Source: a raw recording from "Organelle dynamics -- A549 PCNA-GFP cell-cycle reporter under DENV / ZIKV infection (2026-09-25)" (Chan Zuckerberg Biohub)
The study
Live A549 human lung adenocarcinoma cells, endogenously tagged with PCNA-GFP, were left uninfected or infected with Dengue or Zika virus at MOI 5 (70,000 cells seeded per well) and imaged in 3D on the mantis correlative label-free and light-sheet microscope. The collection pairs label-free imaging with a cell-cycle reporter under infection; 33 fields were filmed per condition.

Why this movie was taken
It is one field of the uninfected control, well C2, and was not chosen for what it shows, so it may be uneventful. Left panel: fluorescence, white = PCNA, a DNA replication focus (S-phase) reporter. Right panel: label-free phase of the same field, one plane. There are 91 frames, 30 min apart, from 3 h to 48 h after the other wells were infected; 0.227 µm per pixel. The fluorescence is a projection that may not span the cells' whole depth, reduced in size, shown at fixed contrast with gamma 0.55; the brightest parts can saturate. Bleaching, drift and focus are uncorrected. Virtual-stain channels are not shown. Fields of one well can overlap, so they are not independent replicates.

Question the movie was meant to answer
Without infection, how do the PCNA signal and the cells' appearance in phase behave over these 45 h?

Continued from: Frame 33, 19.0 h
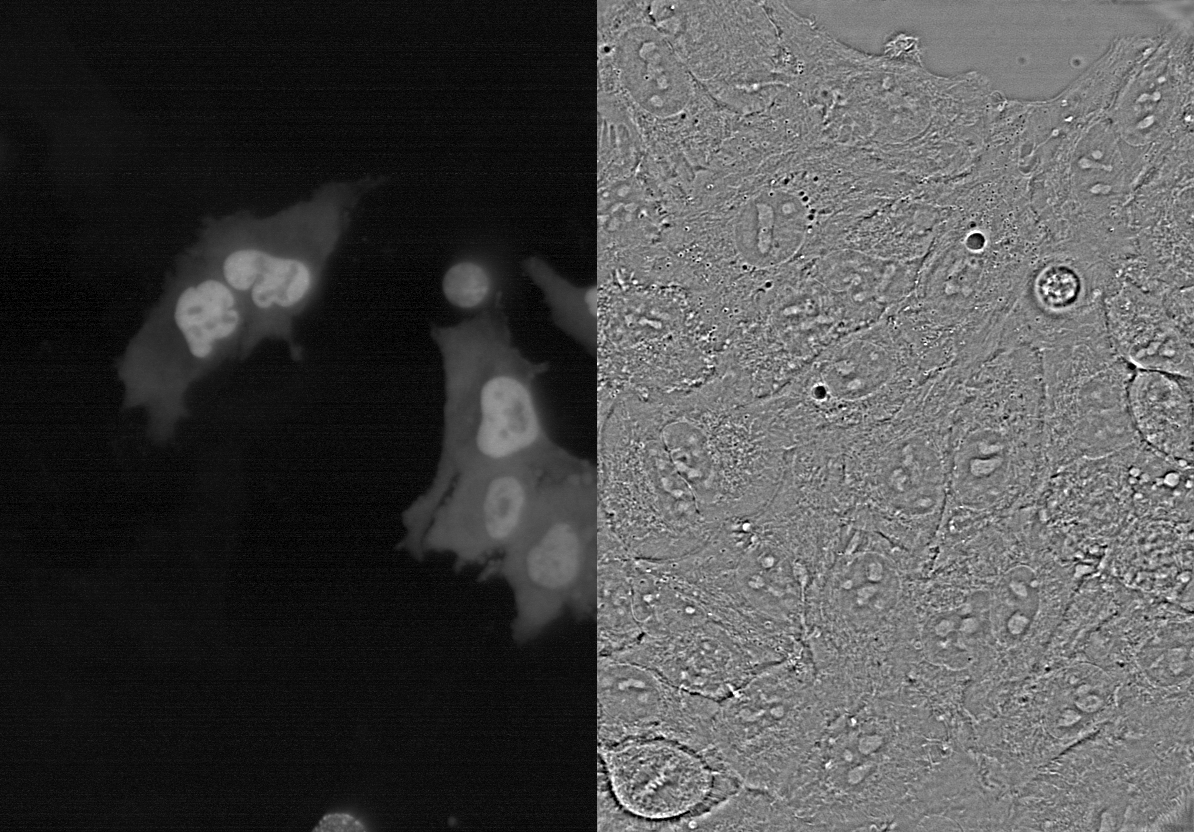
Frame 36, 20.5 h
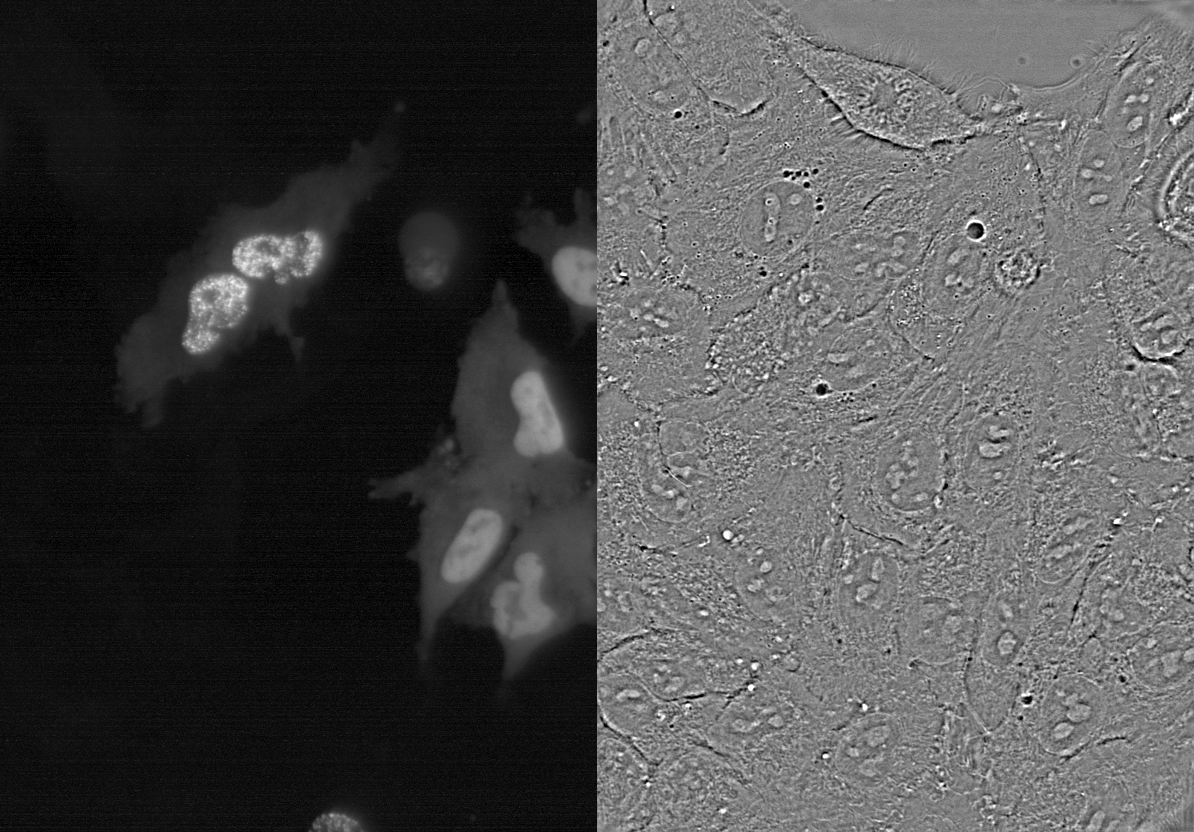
The upper-left sisters have started replicating DNA, about 5 to 5.5 h after their mother divided, so G1 was short. One nucleus goes from smooth PCNA-GFP at 19.0 h to crowded bright foci at 19.5 h, and its sister follows by 20.0 h. Clamps are probably being loaded at early-firing origins from the existing nuclear pool. Such near-synchrony could reflect a shared inheritance, since in other cells damage during the mother's S phase raises p21 in her daughters' G1 (PMC5364389). It is not the rule, because most RPE-1 sisters inherit equal cyclin D1 yet differ in G1 length (PMC5464964). The notched cell's visible daughters are of similar age but stay diffuse, so G1 length varies between families. The labelled nucleus at the lower edge now shows bright separate foci, so it is replicating too.

The newest daughters' nuclei enlarge and brighten from 19.0 to 20.5 h, consistent with PCNA re-import; one becomes lobed as the cells spread.

The small round labelled cell is probably dying. It deforms at 20.0 h, then becomes a dim, swollen body while phase shows collapsing, granular remains, suggesting membrane rupture and loss of soluble PCNA.

The lower-left metaphase cell has flattened by 19.5 h, probably after dividing, and an unlabelled cell beside the upper gap contracts on retraction fibres at 20.5 h, possibly entering mitosis.

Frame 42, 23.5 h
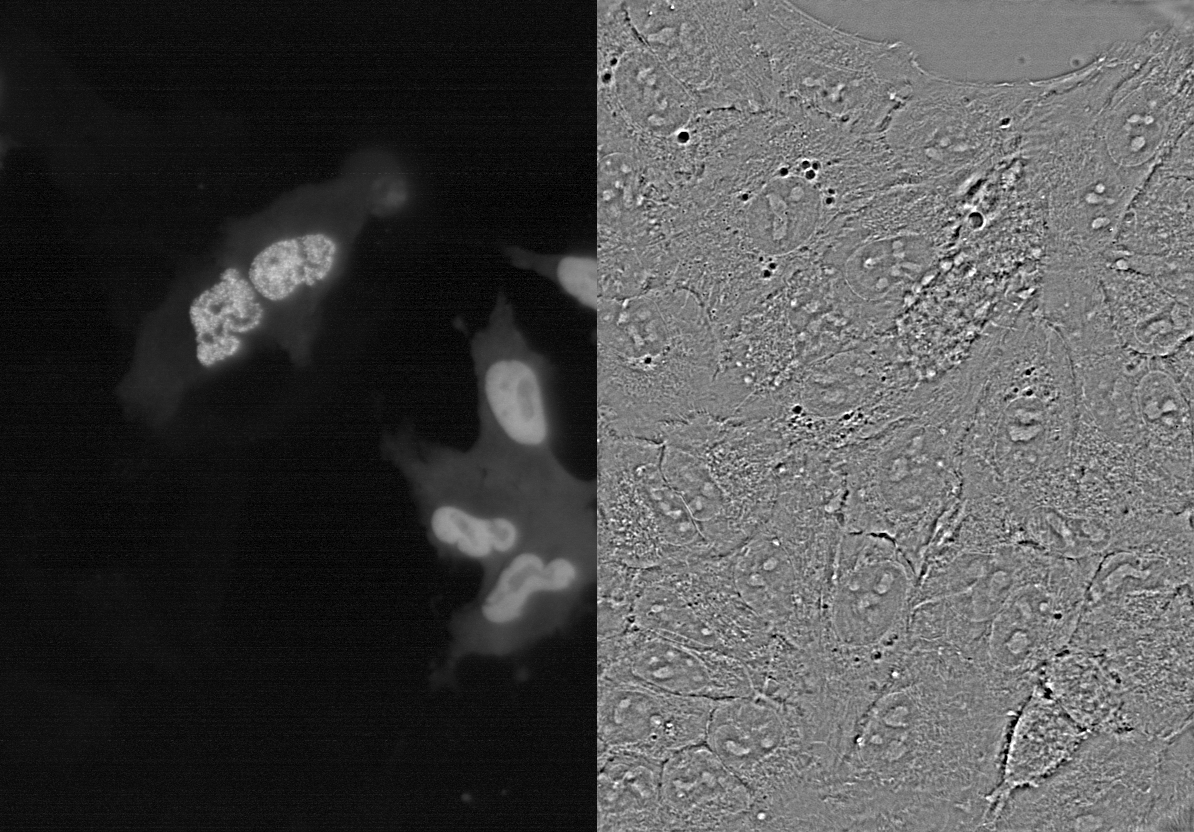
The upper-left sisters continue DNA replication, now about 4 h into S phase. Their PCNA foci become more crowded and merge into a bright mesh around dark spaces, probably nucleoli and chromatin not yet being copied. Neither nucleus shows the few, large foci of late S, so both remain probably in early to mid S and still roughly in step.

The other labelled daughters in view stay diffuse. For the notched cell's family this means a G1 of about 9 h so far, against 5 to 5.5 h for the sisters. One nucleus rounds out and another pinches without foci appearing, so nuclear shape again varies independently of replication.

The cell beside the upper gap did divide, appearing paired at 21.0 h. Two more unlabelled cells round up at 23.0 h: the lower-right one is paired by 23.5 h, while the central one becomes an elongated granular mass, probably respreading daughters.

The dying cell's PCNA-positive remains shrink and shift onto neighbouring cells; engulfment is possible but not shown.

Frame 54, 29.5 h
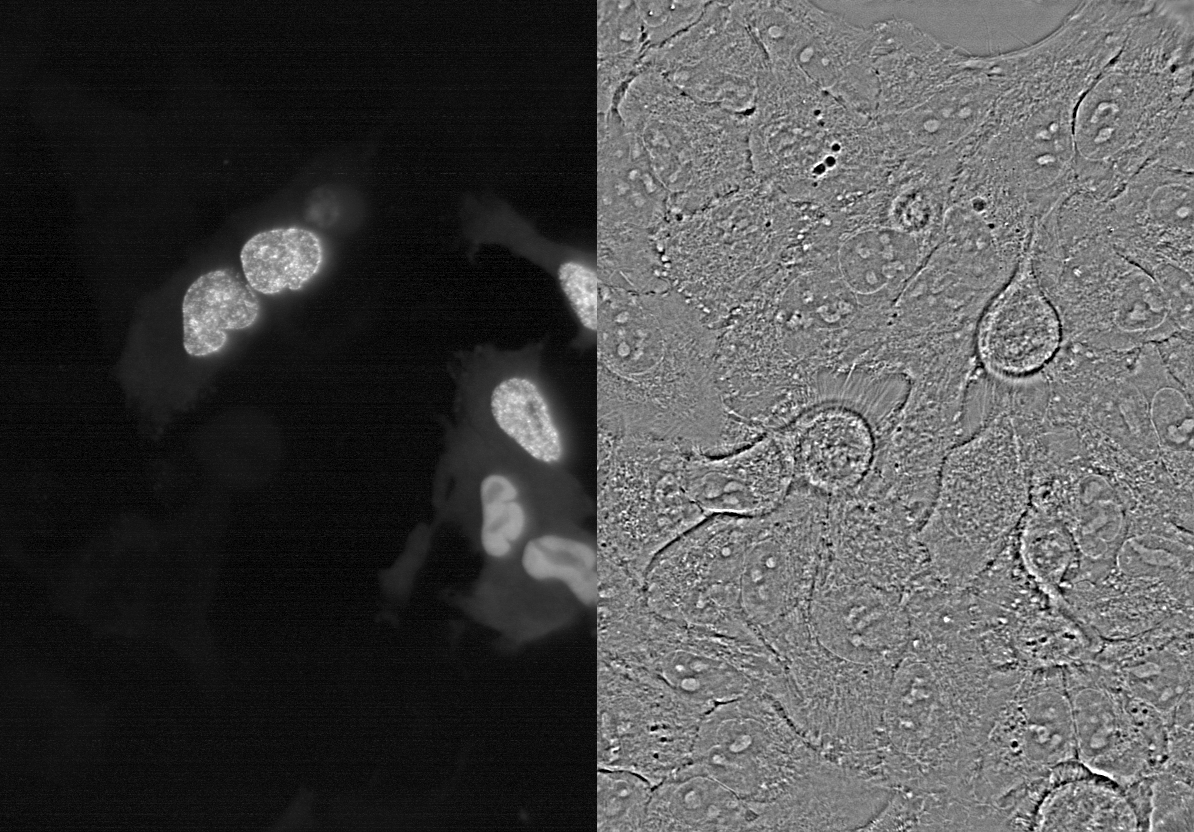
Both daughters of the notched cell enter S phase, and the upper-left sisters advance within it. The lower daughter carries bright clustered foci by 24.5 h. Her sister, which has drifted to the right edge, is focal by 26.5 h. Their G1 phases therefore lasted about 10 and 12 h, roughly twice the upper-left sisters', and the pair enter S 2 h apart. The lobed pair stays diffuse, consistent with G1.

The newly replicating nucleus begins coarse and becomes finer and more even, its PCNA unevenness falling by almost half within 5 h, so coarse foci alone do not mark late S. The right-edge nucleus and the sisters change similarly. In the sisters the mesh fills in, then brighter specks and a rim emerge. About 10 h into S phase, they are probably in mid S, as replication spreads into later domains.

Unlabelled cells still divide: a pair rounds at the upper-left corner at 24.5 h, a cell round at 28.5 h is paired by 29.0 h, and three cells are round now. The central one shows faint signal, either weak PCNA-GFP or autofluorescence.

The dying cell's probable remains persist as a compact granular body beside one sister's nucleus, making engulfment likelier but unproven.

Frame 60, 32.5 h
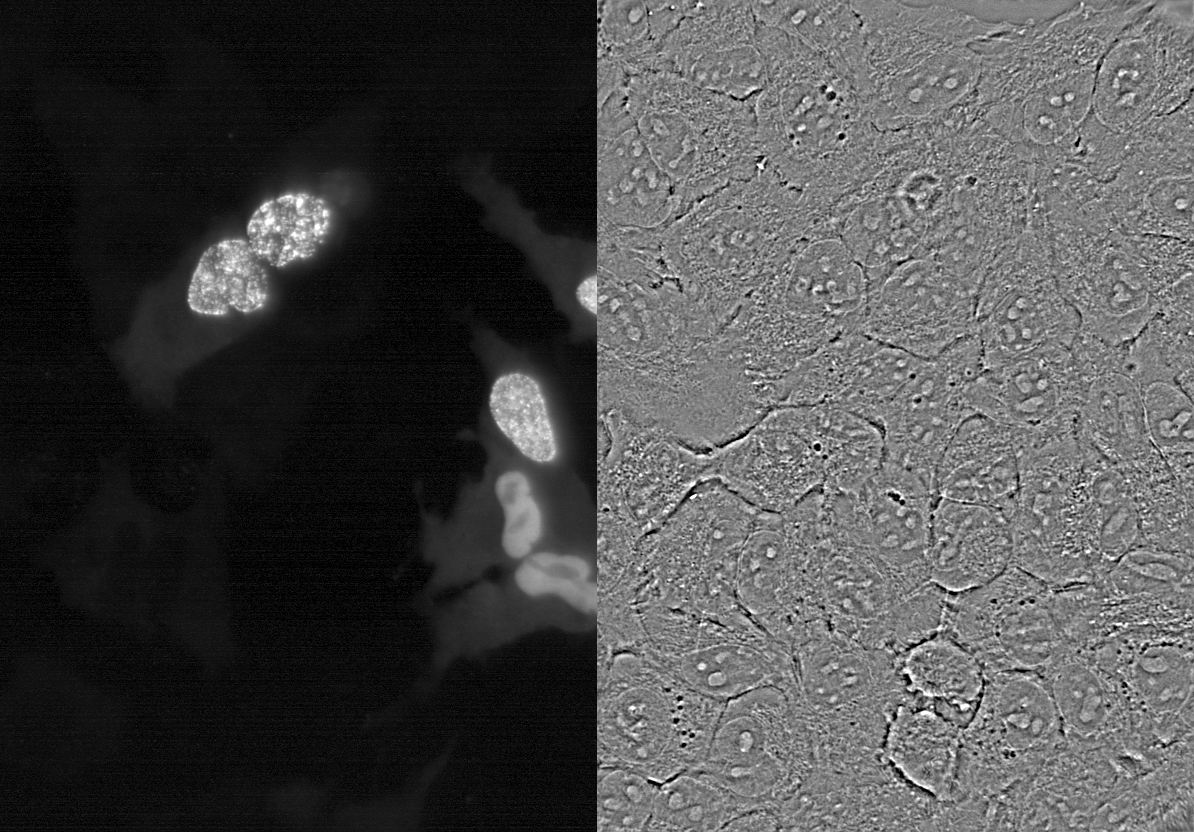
The upper-left sisters move into later S phase, about 13 h after their first foci. Their PCNA separates into larger, brighter foci with wider dark spaces. The upper nucleus changes first, from about 31.5 h, and its sister now lags slightly. Clamps are probably concentrating on late-replicating heterochromatin as earlier domains finish. Neither nucleus has dispersed its foci, so both are still replicating.

The notched cell's lower daughter, about 8 h into S phase, keeps finer foci and a bright rim, consistent with mid S. The lobed pair, the daughters born at 19.0 h, stays diffuse. Their G1 already exceeds 13 h, longer than in either other family.

Unlabelled cells divide briskly: three round cells become pairs between 29.5 and 30.5 h, the central one by 30.0 h, and a lower cell is flat at 31.5 h, round at 32.0 h and a joined pair by 32.5 h. Meanwhile the sheet almost closes the upper gap, which shrinks from about 470 to 150 µm² between 29.0 and 31.0 h.

The dead cell's remains stay a compact, faintly PCNA-positive body beside the upper sister; digestion after engulfment is possible but not shown.

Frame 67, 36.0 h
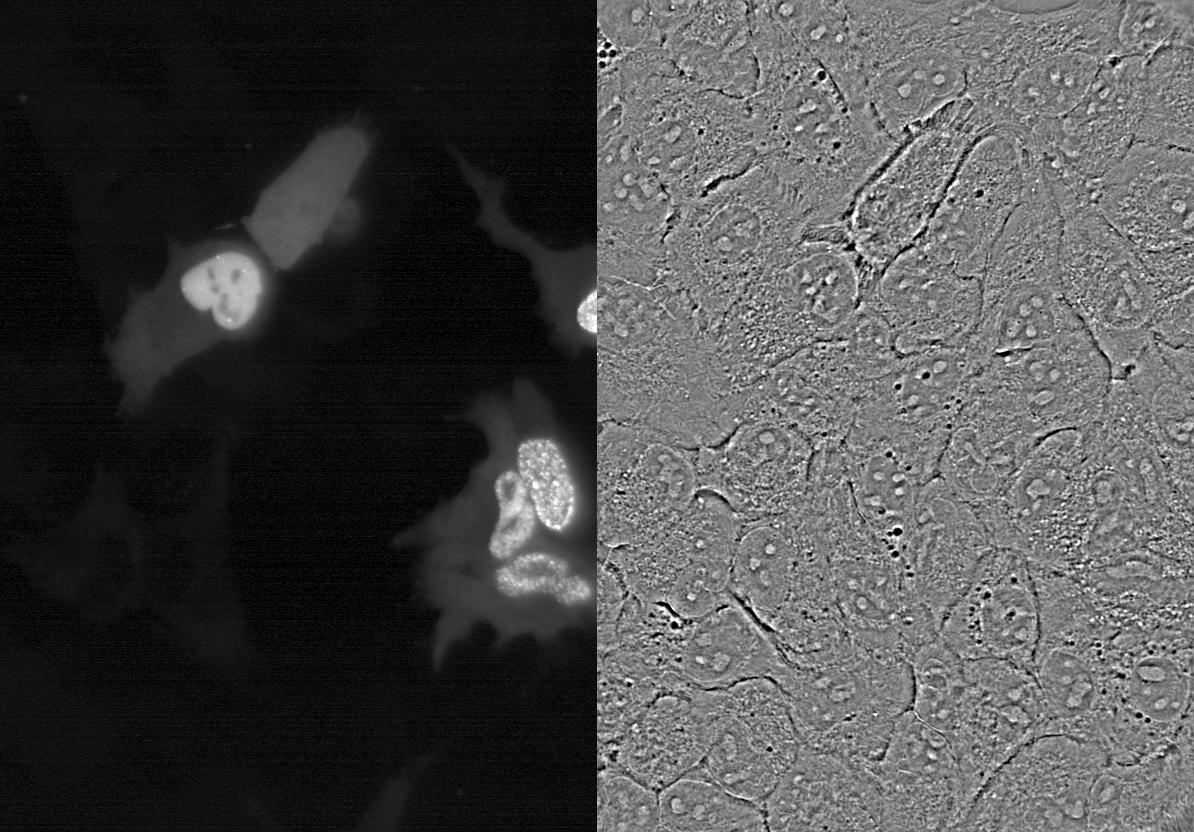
The upper-left sisters finish replicating DNA, and one has already re-entered mitosis. In the upper nucleus PCNA condenses into sparse, large foci by 33.5 h, then disperses by 34.0 h. Its sister follows at 35.0 to 35.5 h, the last foci clustering toward one side, with a few specks remaining. S phase therefore lasted roughly 14 to 16 h, and near-synchronous sisters drifted about 1.5 h apart. By 36.0 h the upper cell's envelope is open and PCNA fills its contracted body, after a G2 of about 2 h, like its mother's. One full cycle, from mother's to daughter's envelope opening, took about 22.5 h, close to the doubling time commonly reported for A549.

The lobed pair enters S phase, one nucleus focal by 34.0 h and the other by 35.5 h. Born by 19.0 h and followed since, they spent about 15 and 16.5 h in G1, so in these families G1 varies far more than G2. The notched cell's lower daughter develops coarser, more separated foci, consistent with mid-to-late S.

The sheet has closed the upper gap by about 35 h, yet cells still divide: an unlabelled lower-left cell rounds at 35.0 h and is granular and respreading by 35.5 h.

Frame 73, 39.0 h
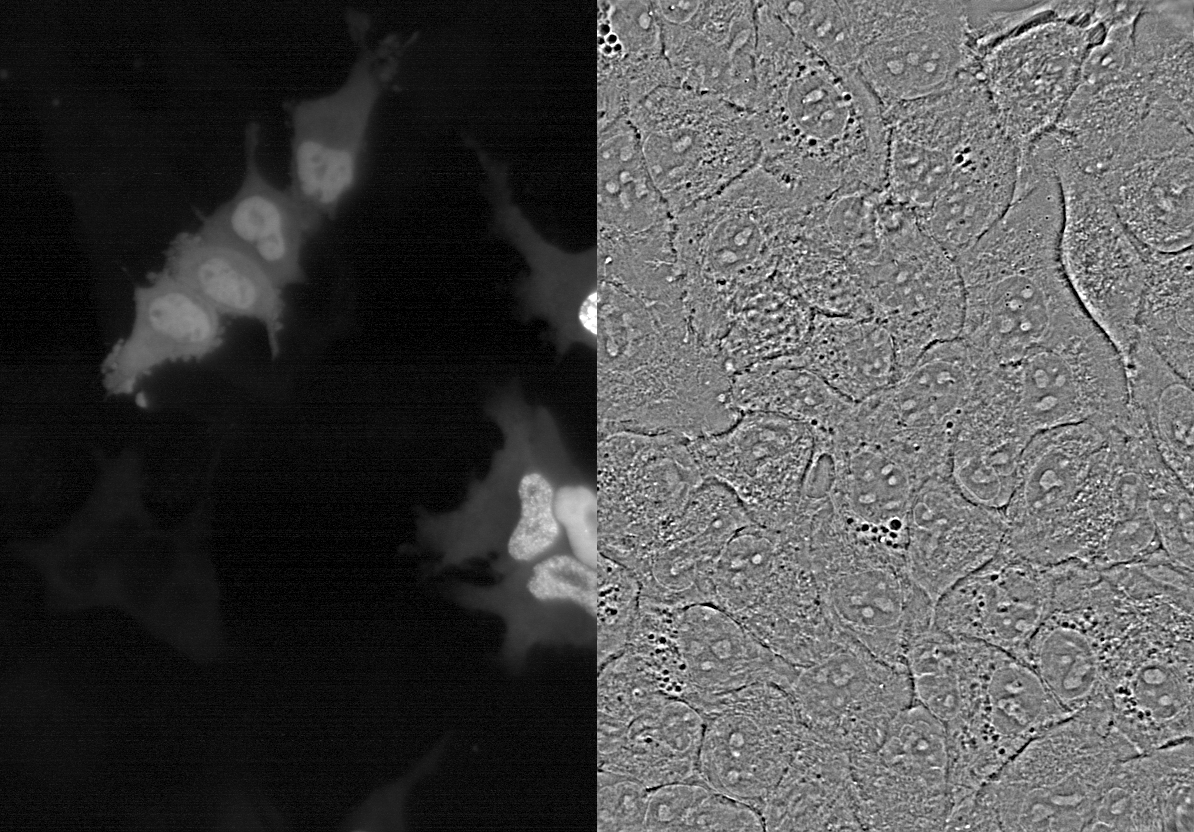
Both upper-left sisters have now divided, leaving four labelled granddaughters. The upper sister is round at 36.5 h and two blebbing daughters by 37.0 h. The lower sister loses its last PCNA speck between 36.5 and 37.0 h, and its nucleoli blur by 37.5 h, consistent with prophase. By 38.0 h it is round, with a faint dark bar through the diffuse PCNA, probably the metaphase plate, and by 38.5 h it is two daughters. Its G2, counted from the dispersal of most foci, lasted about 2 to 2.5 h and its whole cycle about 24.5 h, 2 h longer than its sister's. The granddaughters' nuclei are smooth and regaining PCNA, consistent with early G1; one is already strongly lobed.

The notched cell's lower daughter finishes S phase. Its foci grow large and sparse through 38.5 h, then disperse by 39.0 h, about 14.5 h after they appeared, close to the sisters' S phase. The lobed pair keeps finer foci, consistent with early to mid S.

Two unlabelled cells contract at 39.0 h, one where the upper gap used to be and one toward the right edge, both possibly entering mitosis.

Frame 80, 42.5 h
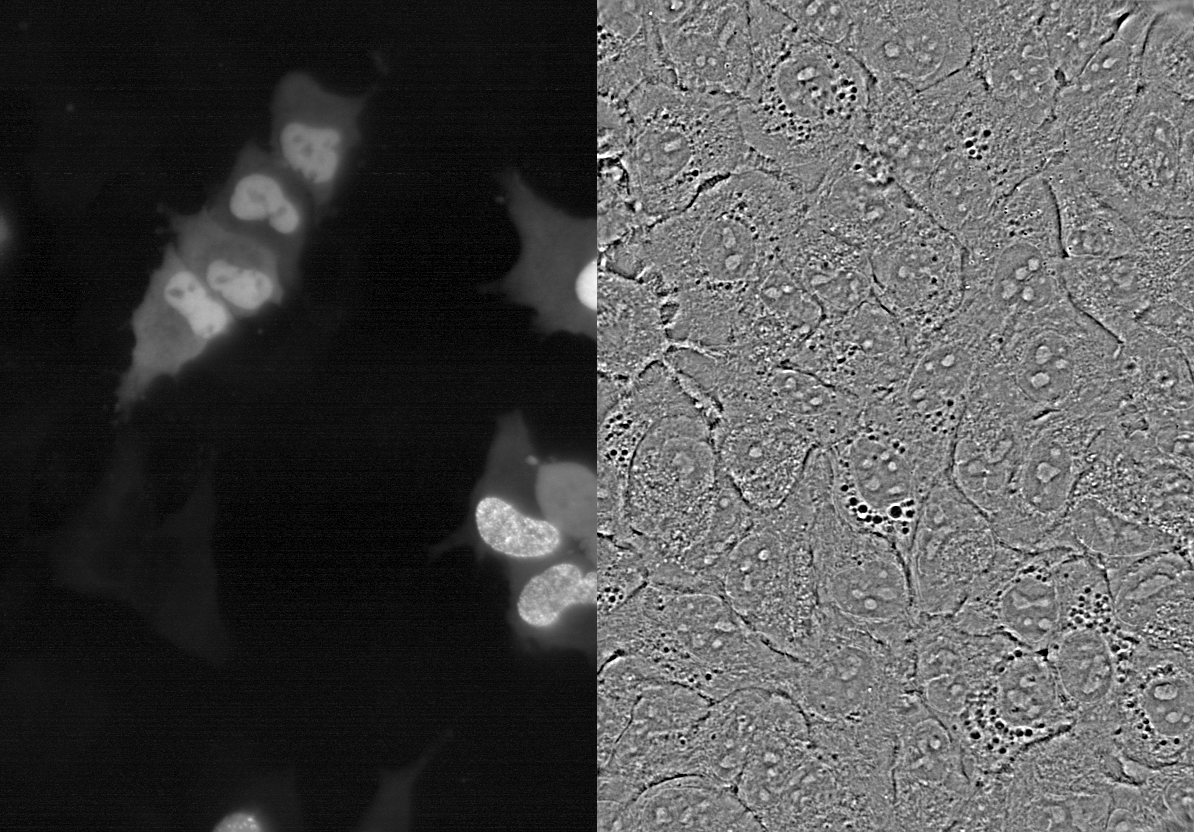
The notched cell's lower daughter enters mitosis. Its nucleus is still intact and diffuse at 40.5 h, but by 41.0 h PCNA has spread through the cell, and phase shows rounding at that edge by 41.5 h. Its G2 was therefore about 1.5 to 2.5 h, and its full cycle, from its mother's envelope opening to its own, about 27 h. The blebbed, smooth body beside the lobed pair at 42.5 h is probably a daughter, although the edge hid the separation.

Her sister at the right edge holds large foci through 41.0 h and is uniformly bright by 42.0 h, so its S phase lasted roughly 15 h. Another labelled nucleus at the lower edge carries large, sparse foci from 41.5 h, only a few by 42.5 h, consistent with finishing S phase. In the lobed pair, foci brighten into clusters with a distinct rim, consistent with mid S. One nucleus unbends without its foci dispersing.

The four granddaughters regain nuclear PCNA and sharp nucleoli but lack foci. The older pair's G1 already equals their mother's, about 5.5 h.

An unlabelled cell rounds at 39.5 h and is paired by 40.0 h, so proliferation continues. Several cells gain large perinuclear droplets, probably lipid stored as crowding increases, though focus could contribute.

